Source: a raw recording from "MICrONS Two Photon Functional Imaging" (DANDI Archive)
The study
The MICrONS project imaged excitatory neurons in about a cubic millimetre of one male mouse's visual cortex (P75-81), at the junction of primary visual cortex and three higher visual areas. The same tissue was later reconstructed by electron microscopy, to relate visual responses to synaptic wiring.

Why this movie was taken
It is one of many recordings, not chosen for what it shows, and may be uneventful. The mouse was awake, head-fixed on a treadmill, with the screen in its left visual field. Single grey panel: two-photon GCaMP6 fluorescence in excitatory neurons, brighter as calcium rises with firing. One plane 600 µm deep (field 8 of 8), 1100 x 620 µm, 2.5 µm per pixel. Clip 0 to 59.39 s, 188 frames, about 0.32 s apart, each averaging 2 raw frames; 0.6 px smoothing, fixed contrast, gamma 0.8; we corrected no motion or bleaching. Screen: rendered 3D scene to 3.8 s; film excerpt 3.9-13.9 s; 3D scene 14.0-23.9 s; drifting oriented noise 24.0-39.0, 39.1-54.1 and from 54.2 s past the end. Treadmill speed is 0.0 cm/s in every 3 s bin; no pupil values are listed. View may be rotated or mirrored; no areas or cells are labelled.

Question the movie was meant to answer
Does fluorescence in this deep plane change over the minute, where, and does any change relate to what is on the screen?

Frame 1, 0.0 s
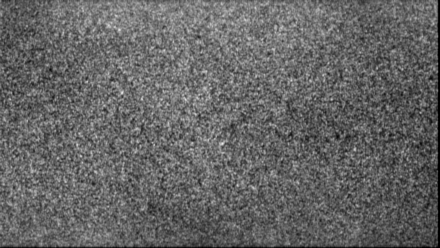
The tissue here is deep visual cortex at the border between V1 and its higher areas; at 600 µm the plane probably cuts layer 5. In mouse cortex, the excitatory neurons of this layer are pyramidal cells that gather input from the layers above, from neighbours and from thalamus. They send output to other cortical areas, striatum, thalamus and midbrain. When such a cell fires, calcium enters through voltage-gated channels, binds GCaMP6 and brightens it within a few hundred milliseconds or less; the signal then fades over roughly a second, so bursts show better than single spikes. The recording probes whether these cells follow the screen as it moves from a rendered scene to film, back to a scene, and then to drifting noise, in an awake mouse that is not running.

At this moment, with the rendered scene on, the plane gives a weak, grainy glow. One cell-sized spot near the centre is brighter than its surroundings and may be a firing neuron, but a single frame cannot separate it from photon noise, which is strong at this depth. Other neurons may be silent or firing too sparsely to detect. Broad dimmer regions, toward the sides and along one edge, probably reflect overlying vessels or uneven labelling and excitation rather than differences in firing.

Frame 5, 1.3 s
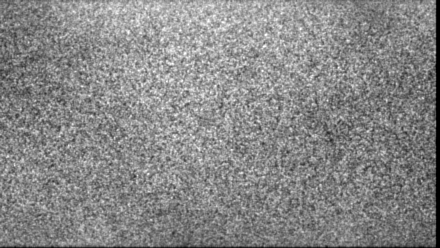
The tissue's fluorescence rises across the whole plane, while a single neuron near the centre follows its own course. The shared signal stays low until about 0.6 s, starts up by 1.0 s and is about half as bright again at 1.3 s, while the same rendered scene is nominally on the screen. The dim zones brighten along with the upper middle. The central spot, about the size of a cell body, is bright through 1.0 s and fainter at 1.3 s; its persistence suggests a neuron that had already fired before the shared rise began.

If the shared rise is calcium, it probably comes from neuropil, the mesh of axons and dendrites, firing together. In other densely labelled GCaMP6 mice, out-of-focus light already equals in-focus light at about 450 µm (PMC6984806), so much of this glow may come from tissue above the plane. In other mice that are standing still, noradrenaline and acetylcholine axons are more active during small pupil dilations (PMC5105162), so arousal could drive it without running. Screen light reaching the detector, or a change in laser power or detector gain, could also do so; it is not yet evidence of a visual response.

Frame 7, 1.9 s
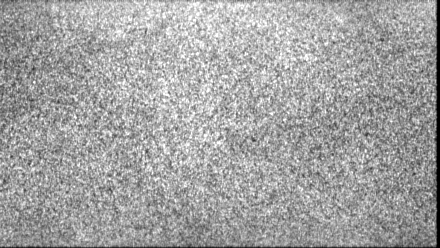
The tissue's fluorescence keeps climbing, so the earlier "broad step" is better described as a ramp that has lasted about a second: the plane is brighter at 1.6 s and slightly brighter again at 1.9 s. The upper and central tissue, already the strongest emitter, gains most in absolute terms; the dim zones rise less and remain dim, although in proportion most of them gain about as much. The neuron near the centre stays brighter than its surroundings but does not swell with the glow.

Such a graded, shared rise suits calcium building up in neuropil as many axons and dendrites become active together, probably with a large share from out-of-focus processes nearer the surface. GCaMP6 sums spikes over hundreds of milliseconds, so sustained firing would produce a ramp. A gain that scales with local brightness argues against screen light adding equally everywhere, and the graded course against an instantaneous laser or gain switch. A slow change in excitation, or a vertical shift of the brain, remains possible. The same scene is nominally still showing, so no stimulus switch explains the rise; arousal is a guess without pupil data.

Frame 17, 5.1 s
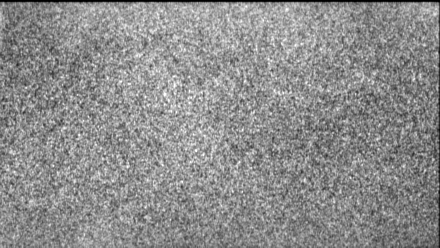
The shared fluorescence now fades, so the rise was a transient lasting a few seconds and not a lasting change of state. The tissue peaks at 2.5-2.9 s at roughly twice its starting level, is slightly dimmer by 3.5 s, drops clearly by 4.1 s, holds to 4.8 s and is dimmer again at 5.1 s. The upper and central tissue loses most in absolute terms. The central neuron, already fading, is level with its surroundings by about 3.5 s.

If this is calcium, many neuropil processes probably stopped firing together, and GCaMP6 dimmed as pumps and exchangers cleared the ion. The clear drop spans the switch to film at 3.9 s, but the fade starts earlier, so the film probably did not trigger it.

The blank margin moves from one edge to another, but this comes from the file's realignment: the tissue's fine texture itself stays in place to within about 2.5 µm. Sideways brain movement is therefore unlikely to explain the rise or the fade; a shift in depth is not excluded.

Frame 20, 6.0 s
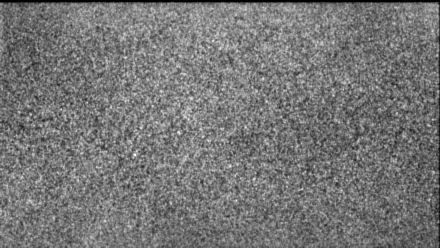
The shared fluorescence keeps fading through the film excerpt, in small steps from 5.1 to 6.0 s. The upper and central tissue, which gained most during the rise, is still losing most, and its contrast with the dim zones shrinks. A slightly brighter spot near the centre at 6.0 s is absent in the frames before it, so it cannot be called an active neuron.

If this is calcium, the decline has now lasted about 3 s. That is rather long for GCaMP6 decay after an abrupt stop, so the neuropil's firing probably tapered off, rather than simply stopping as I suggested. The film has played for two seconds without a visible population response, although sparse firing could hide in the photon noise.

The tissue's fine texture stays in place while the dimming continues, so sideways brain movement does not explain it. Slow drift in depth or excitation remains possible.

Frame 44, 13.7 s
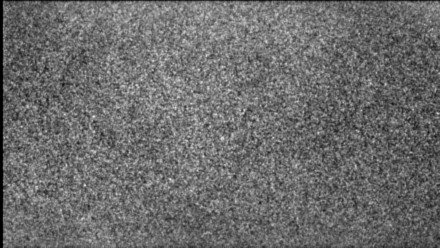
The tissue's shared fluorescence finishes fading and then rises a second time. It is lowest at 8.6 s, jumps briefly at 9.2-9.5 s, dips at 9.8 s, then builds to a peak near 11.4 s. It falls to a low by 12.7-13.3 s and is just edging up at 13.7 s. The central and lower central tissue gains most, even in proportion, while the darker of the two dim side zones gains least; no neuron emerges as a cell body.

A rise that recurs and reverses argues against bleaching or one-way drift in depth or excitation, which I had left open for the fade. Its uneven strength from region to region also fits a uniform laser or gain change poorly. If it is calcium, the neuropil probably passes through brief episodes of joint firing, here a short bout and then a longer one. In other still mice, small pupil dilations come with surges in noradrenaline and acetylcholine axons (PMC5105162), so arousal could pace such episodes, but that remains a guess here.

The film runs throughout, so no stimulus switch triggers this rise, though a scene change within the film could. Vertical brain movement could still contribute.

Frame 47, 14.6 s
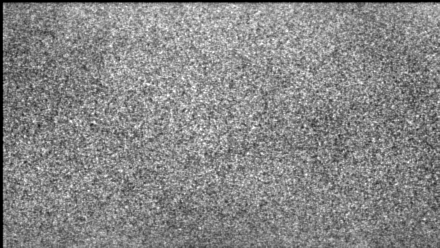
The tissue's shared fluorescence rises a third time, just as the film gives way to the rendered scene. A small gain is already present in the last film frame at 13.7 s; the signal is brighter at 14.0 s, clearly so at 14.3 s and brighter again at 14.6 s. The gain spreads widely but is proportionally largest in the darker side zone, about half as bright again against about a third in the middle. That reverses the film-time rise, which favoured the central tissue. No neuron emerges as a cell body.

If this is calcium, the new scene may be driving many axons and dendrites together, with a different regional balance because the part of the view, or the area, being driven has changed. In other mouse recordings, visual cortex fires within about a tenth of a second of an image change, and GCaMP6 builds over the next few hundred milliseconds, which fits this ramp. But one coincidence is weak evidence: the rise may begin slightly early, a similar one came mid-film, and the switch to film brought none.

Screen light alone would more likely step up equally everywhere, and a uniform excitation change would not alter the regional balance.

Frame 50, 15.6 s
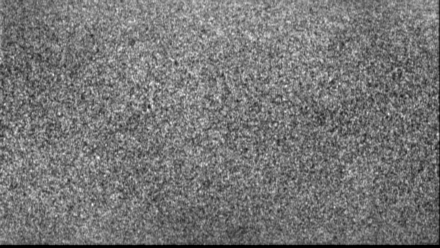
The tissue's third shared rise is already ending: fluorescence peaks at 14.6 s, is slightly lower at 14.9-15.2 s and clearly lower by 15.6 s, although the rendered scene stays on. The upper and central tissue again loses most in absolute terms, the darker side zone keeps more of its gain, and no neuron emerges as a cell body.

If this is calcium, the neuropil's joint firing lasted only about a second, and GCaMP6 is dimming at a rate that fits normal calcium clearance. A brief response to scene onset that then adapts would look like this, but so would a short arousal fluctuation. The shifted regional balance outlasts the peak, as if the scene had changed where activity is concentrated as well as how much there is. Steady screen light fits poorly, unless the scene itself darkens.

The tissue's fine texture stays in place across the fade, so a sideways brain shift does not explain it. The smoother grain probably comes from realignment, so fewer bright specks do not mean fewer active cells.

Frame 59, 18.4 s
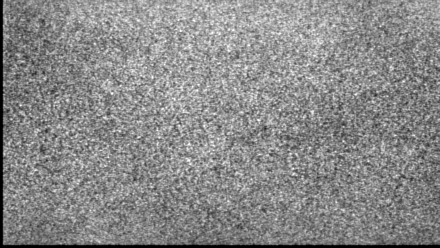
The tissue's shared fluorescence bottoms out and then rises a fourth time, with the rendered scene running throughout. It dims further from 15.6 s to a low near 16.2 s, stays low until about 17.5 s, is brighter at 17.8 s and clearly brightest at 18.4 s. The upper and central tissue is again brightest, but the darker side zone keeps the relative advantage it gained as the scene came on: during the low it sits near its usual level while the central and lower tissue falls about a tenth below its own. No neuron emerges as a cell body.

If this is calcium, axons and dendrites across the plane are probably firing together again, with GCaMP6 building up over about a second. No stimulus switch accompanies this rise, which weakens the scene-onset reading of the third one; motion or brightness changes within the scene could still drive both. Spontaneous fluctuations in cortical state, perhaps tied to arousal, fit at least as well for the shared swing, while the lasting change in regional balance fits the scene better.

A change in depth is still possible, but would not easily favour one region for so long.

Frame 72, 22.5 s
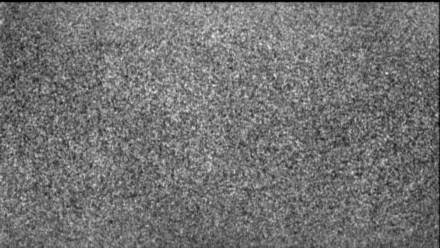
The tissue's fourth shared rise lasts longer than the third, in three bouts, and then fades, all within the same rendered scene. Fluorescence peaks at 18.7 s, dips at 19.4-19.7 s, recovers by 20.3 s, eases and recovers again at 21.6 s, then falls by about a fifth within a second to a clearly dimmer state at 22.5 s. The upper and central tissue remains the brightest, the dim side zones fade with it, and no neuron emerges as a cell body.

If this is calcium, the dips and recoveries suggest closely spaced bouts of neuropil firing, each ending before GCaMP6 had lost most of its calcium, and the last fall is about as fast as the indicator normally dims. Scene content could pace such bouts, but with no stimulus switch here, spontaneous state fluctuations fit as well.

The darker side zone still holds a small relative advantage over the central and lower tissue, smaller than at the start of the scene. The fine texture stays in place, so sideways movement does not account for the dips or the fade; vertical movement would not show there.

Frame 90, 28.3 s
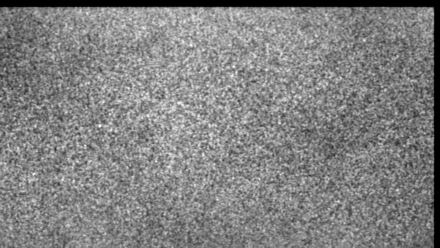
The tissue's shared fluorescence falls as the scene gives way to drifting noise, then rises a fifth time well after the switch. It bumps up at 22.9-23.2 s, is already declining by 23.5 s, is dimmer at 24.5 s, lowest around 25.1-26.4 s, and clearly higher across the plane by 27.3 s. It stays high at 28.3 s, and no neuron emerges clearly as a cell body. The relative advantage of the darker side zone, set up as the scene began, has gone by about 25 s.

If this is calcium, the neuropil starts firing together about two and a half seconds after noise onset, too late for a simple onset response. In the related MICrONS directional stimulus, a fifteen-second block holds 16 randomly ordered directions, roughly one per second (PMC10054929), so a later direction could drive it; a spontaneous, perhaps arousal-linked, fluctuation fits as well. Two of the three stimulus switches have now brought no prompt rise. The drop began before the switch, so continued tapering explains it more simply than a darker screen.

The fine texture stays in place through the fall and the rise, so sideways movement does not explain these swings, although depth changes remain possible.

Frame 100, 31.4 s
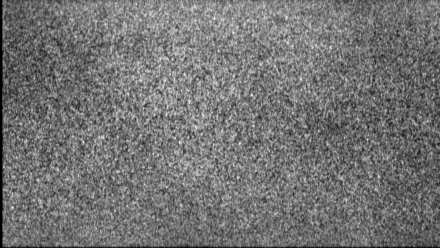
The tissue's fifth shared rise holds for about three seconds and then drops while the drifting noise stays on. Fluorescence stays near its peak from 28.3 to 30.5 s, with only small ripples, falls at 30.8 s and is lower by about a fifth at 31.4 s. Both the upper and central tissue and the dim side zones lose signal, and no neuron emerges as a cell body.

If this is calcium, neuropil firing was sustained through the plateau and then fell off fairly abruptly, because the dimming over less than a second is about as fast as GCaMP6 normally loses the ion. No stimulus switch accompanies the fade; changes within the noise or a passing shift in cortical state, perhaps arousal, could each explain it.

The tissue's fine texture stays in place throughout, so sideways brain movement explains neither the plateau nor the drop; depth remains unmeasured. The grain sharpens and softens with realignment, so it says nothing about active cells.

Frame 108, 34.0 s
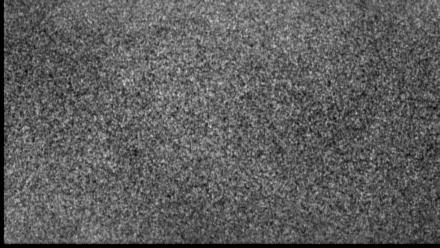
The tissue's shared fluorescence pauses in its decline and then resumes it, all under the same drifting noise. It holds roughly steady from 31.4 to 32.7 s, eases at 33.0 s and is about a fifth dimmer than at 31.4 s by 34.0 s. The upper and central tissue and the dim side zones fade together, and no neuron emerges as a cell body.

If this is calcium, the fifth episode is ending in steps over several seconds. GCaMP6 would dim faster than this after an abrupt stop, so the neuropil probably kept firing at a reduced rate through the pause before falling off further. The noise has now played for ten seconds without holding the population at a high level, and no stimulus switch accompanies this step. A change within the noise or a drop in arousal remains a guess.

The fine texture keeps its place during the fade, so sideways movement is not the cause; a slow change in depth could still contribute.

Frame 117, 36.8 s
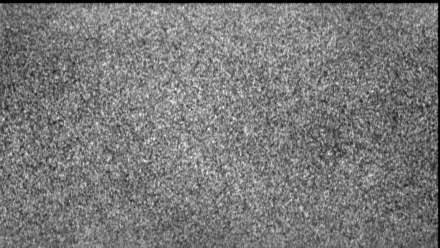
The tissue's shared fluorescence sinks to its lowest level so far while at least two single neurons light up, and then the whole plane rises a sixth time. The glow is nearly flat from 34.6 to 36.2 s, jumps at 36.5 s and is almost half as bright again by 36.8 s. During the low, a cell-body-sized spot beside the darker side zone stands above its surroundings from about 34 to 36 s. A second, on the opposite side of the plane, does so more briefly around 35 s; both are faint and need several frames to tell from noise.

If the shared rise is calcium, many axons and dendrites became active within roughly half a second, faster than in the first rise. The two neurons show that single cells can fire while joint neuropil activity is weak, so the glow is not simply a readout of their firing. The noise has been on for ten to twelve seconds and the next switch is still to come; a direction within it could drive such cells, and that or a spontaneous fluctuation could trigger the rise.

The fine texture does not move with the rise, so a sideways brain shift does not explain it, although a depth change could brighten the plane.

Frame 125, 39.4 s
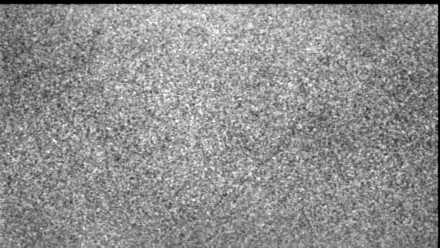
The tissue's sixth shared rise proves brief, and a seventh, stronger one begins before the drifting noise is replaced by its next segment. Fluorescence peaks at 37.2 s, drops by 37.8 s and is lowest at 38.1 s. It is recovering at 38.4 s, clearly high at 39.1 s and higher still at 39.4 s. The upper and central tissue gains most, the dim side zones brighten too, and no neuron emerges as a cell body.

If this is calcium, neuropil firing fell abruptly, since the dimming is about as fast as GCaMP6 normally loses calcium, and then resumed. The switch at 39.1 s cannot have started this rise, though it could add to the latest part. Changes within the earlier noise, or a spontaneous, perhaps arousal-linked, fluctuation fit better.

The tissue's fine texture keeps its place through the fall and rise, so a sideways brain shift is not needed for such swings; vertical movement remains possible.

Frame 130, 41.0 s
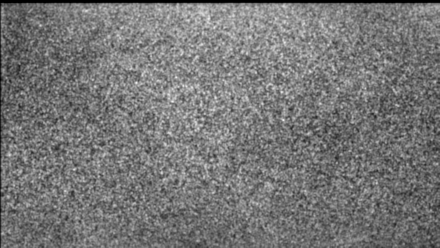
The tissue's seventh shared rise stays near its peak for less than a second, then fades while the new noise segment keeps playing. Fluorescence is high from 39.4 to about 40.0 s, eases at 40.3 s and is lower by about a fifth at 41.0 s. The upper and central tissue and the dim side zones lose signal together, and no neuron emerges as a cell body.

If this is calcium, firing across the neuropil probably dropped after about 40 s, and GCaMP6 dimmed over roughly a second, close to its normal decay. The switch at 39.1 s brought no separate second climb. An onset response could have helped hold the peak briefly, but it cannot be separated from the rise already under way, and the noise did not sustain it. A spontaneous, perhaps arousal-linked, episode remains at least as likely.

The fine texture does not slide during the fade, so sideways movement is not its cause; a depth change could still contribute.

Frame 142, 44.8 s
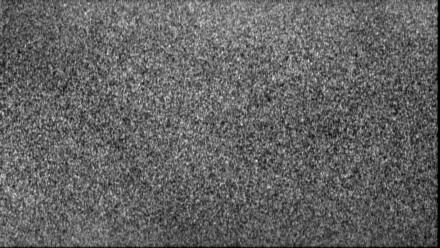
The tissue's shared fluorescence completes its quick fall and then sinks in steps under the same drifting noise. It drops further at 41.3 s, recovers briefly at 41.9 s, sinks to 43.2 s, recovers a little less at 43.8 s, and is clearly dimmer by 44.8 s. Each rebound and each trough is lower than the one before. The upper and central tissue and the dim side zones swing together, and no neuron emerges clearly as a cell body.

If this is calcium, the seventh episode ended with a quick drop and then small, waning bouts of neuropil firing about two seconds apart, each too weak to restore the peak. GCaMP6 decay alone would have finished sooner and without rebounds. The noise segment has now played for over five seconds without a new large rise, so steady noise does not hold the population active, though its changing directions could pace the small bouts and sparse firing could hide in the photon noise.

A slow change in depth could account for part of this loss, but not easily for the rebounds.

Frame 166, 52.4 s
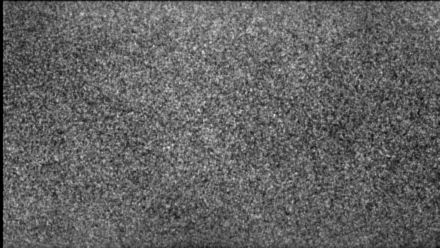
The tissue's shared fluorescence shows one more small bout, stays low for about four seconds and then rises an eighth time, still within the same noise segment. It reaches a low at 45.1 s, bumps up at 45.7 s, varies little from 46.4 to 50.5 s, is clearly brighter across the plane at 51.1 s and has lost that gain by 52.4 s. Against the dim glow, a few faint cell-sized spots stand out for a second or more, one near 47 s, one in the lower central tissue around 48-50 s and one near the edge at 50-51 s. They are probably single neurons firing.

If the shared rise is calcium, many axons and dendrites fired together briefly, and GCaMP6 dimmed within about a second, close to its normal decay. No stimulus switch is near. The sixth rise also came about twelve seconds into a noise segment, but the direction order is randomised from block to block in related MICrONS stimuli (PMC10054929), and the fifth, under three seconds in, has no large counterpart here. A repeatable stimulus-locked response is therefore not established, and a spontaneous, perhaps arousal-linked, episode remains likely.

A depth change could contribute, but single cells lighting separately are easier to explain by firing.

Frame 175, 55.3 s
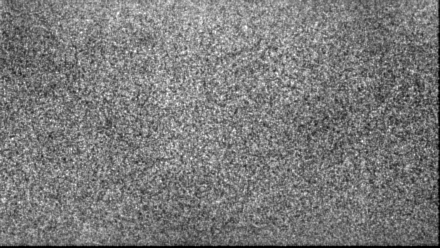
Several single neurons light up at once late in the noise segment, and then the whole plane begins a ninth rise after the switch to the last one. One cell body in the upper middle climbs from about 52.5 s, stays bright from 53.4 to about 55 s and is fading by 55.3 s. A second, farther down toward the darker side zone, peaks near 54 s. At least three fainter ones, scattered across the plane, brighten between 52.7 and 54.6 s. Each is about 12-15 µm across and stays lit for seconds, as GCaMP6 does after sustained or repeated firing. All start before the switch at 54.2 s, so the new segment did not trigger them; directions late in the old segment, or spontaneous firing, could have.

The shared glow is low at 52.7-53.0 s, edges up from 53.4 s, is flat at 54.0-54.6 s, and is clearly brighter across the plane at 55.3 s. If this is calcium, neuropil firing increases mainly about 0.7 to 1.1 s after the switch. An onset response is possible, but the first noise onset brought a drop and the second came after a rise had started, so a spontaneous episode fits as well.

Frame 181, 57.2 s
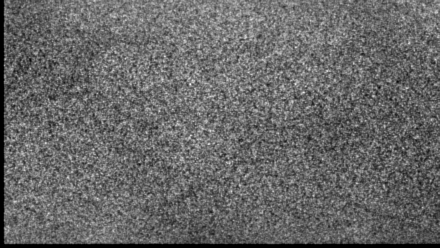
The tissue's ninth shared rise lasts about a second and then fades while the last noise segment keeps playing. Fluorescence stays high from 55.3 to about 56.2 s, eases at 56.5 s and is clearly lower by 56.8-57.2 s. The upper and central tissue and the dim side zones lose signal together.

If this is calcium, neuropil firing probably fell after about 56.2 s, and GCaMP6 dimmed over the next second, close to its normal decay. A brief onset response that adapts would look like this, but so did the eighth episode, which had no switch near it, so the timing does not favour a visual cause over a spontaneous, perhaps arousal-linked, one.

The upper-middle neuron fades to near its baseline by about 57 s, as expected once it stops firing and clears its calcium. Its neighbour toward the darker side zone stays weakly lit through most of this time, and another cell in the upper tissue brightens briefly at 56.2-56.8 s. The upper-middle neuron dims while the shared glow is still high, so single cells and the glow again follow separate courses.

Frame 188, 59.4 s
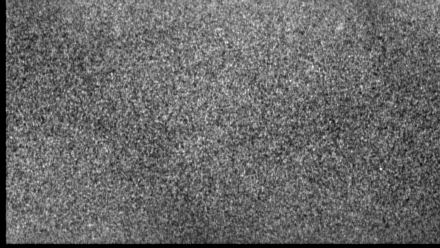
The tissue's shared fluorescence reaches a low after the ninth episode and, at most, begins to recover as the recording ends, while single neurons keep firing. It dims slightly further from 57.2 to 57.8 s, stays low to 58.8 s, and is modestly brighter at 59.1-59.4 s, under the same noise. If this is calcium, joint neuropil firing has become weak and may be picking up again, but two frames are too few to call a tenth episode.

A cell body or thick process in the upper tissue, toward the darker side zone, brightens again from about 58.1 s and is brightest at the end. It lies about 215 µm from the upper-middle neuron, so it is a different cell. A fainter spot in the central tissue is lit at 57.8-58.4 s.

Over the minute, the shared glow rises and falls broadly and repeatedly with no consistent relation to stimulus switches. Its regional balance did shift when the second rendered scene came on. Spontaneous, perhaps arousal-linked, activity remains my best guess for the shared swings. Depth movement is now a weaker rival, because the tissue's fine texture looks much the same in bright and dim frames.

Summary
Excitatory neurons deep in this cortex, probably in layer 5, take calcium in when they fire, and GCaMP6 turns that into light. Most of what changes is a shared glow, probably from neuropil (axons and dendrites); in densely labelled mice, out-of-focus light equals in-focus light by about 450 µm (PMC6984806), so much of it may come from tissue above. The glow is low at 0.0 s, roughly doubles by 2.5-2.9 s and fades to a low at 8.6 s. Further rises peak near 11.4, 14.6, 18.7-21.6, 28.6-30.5, 37.2, 39.4-40.0, 51.1 and 55.9 s. Several end within about a second, near normal GCaMP6 decay, while others step down over seconds. The lowest level is at 34.3-36.2 s and the longest quiet stretch at 46.4-50.5 s. The signal shows no lasting decline: 59.4 s is no dimmer than 0.0 s. Over a dozen faint, cell-sized transients also appear, most in the last ten seconds. The tissue's fine texture stays in place to within about 2.5 µm and looks alike in bright and dim frames, so movement is an unlikely main cause.

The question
The movie answers this partly. Fluorescence clearly changes, repeatedly and across the whole plane, roughly in proportion to local brightness. A link between the shared glow and the switches is not established. Of five, that at 14.0 s coincides with a rise (which may start a frame early) and that at 54.2 s is followed by one about a second later (55.3 s). The switches at 3.9 and 24.0 s fall within declines, and the rise around 39.1 s had already begun. Other rises come without a switch. The best candidate for a screen effect is regional: as the second scene came on, the darker side zone gained on the central and lower tissue and kept some advantage until near the scene's end. This happened once. The single neurons bright near 54 s all started before the switch at 54.2 s; responses to content within clips cannot be tested here.

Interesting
1. The shared glow swells repeatedly while the treadmill is still. I am fairly sure of the swings but not of their cause. Arousal is a guess: in four other recordings of this mouse, a similar glow did not consistently follow pupil size averaged over 3 s. Finer pupil and whisking data, repeated identical clips and a calcium-insensitive fluorophore would separate arousal, stimulus and artefact.

2. Single neurons and the glow follow separate courses: two neurons were active near 35 s while the glow was at its lowest, and the upper-middle neuron was brightest at 53.4-55 s, mostly before the ninth rise. I am confident for the brightest few cells and less so for the faint ones. Three-photon imaging of this layer, or electrical recording, would show whether the glow reflects deep firing or activity above.

3. The regional balance shifted between film and second scene. Different visual areas, or different parts of the visual field, may have been driven. I am confident that the difference is real and unsure that the scene caused it. Repeating both clips, with relative-change maps aligned to area borders and retinotopy, would test it.

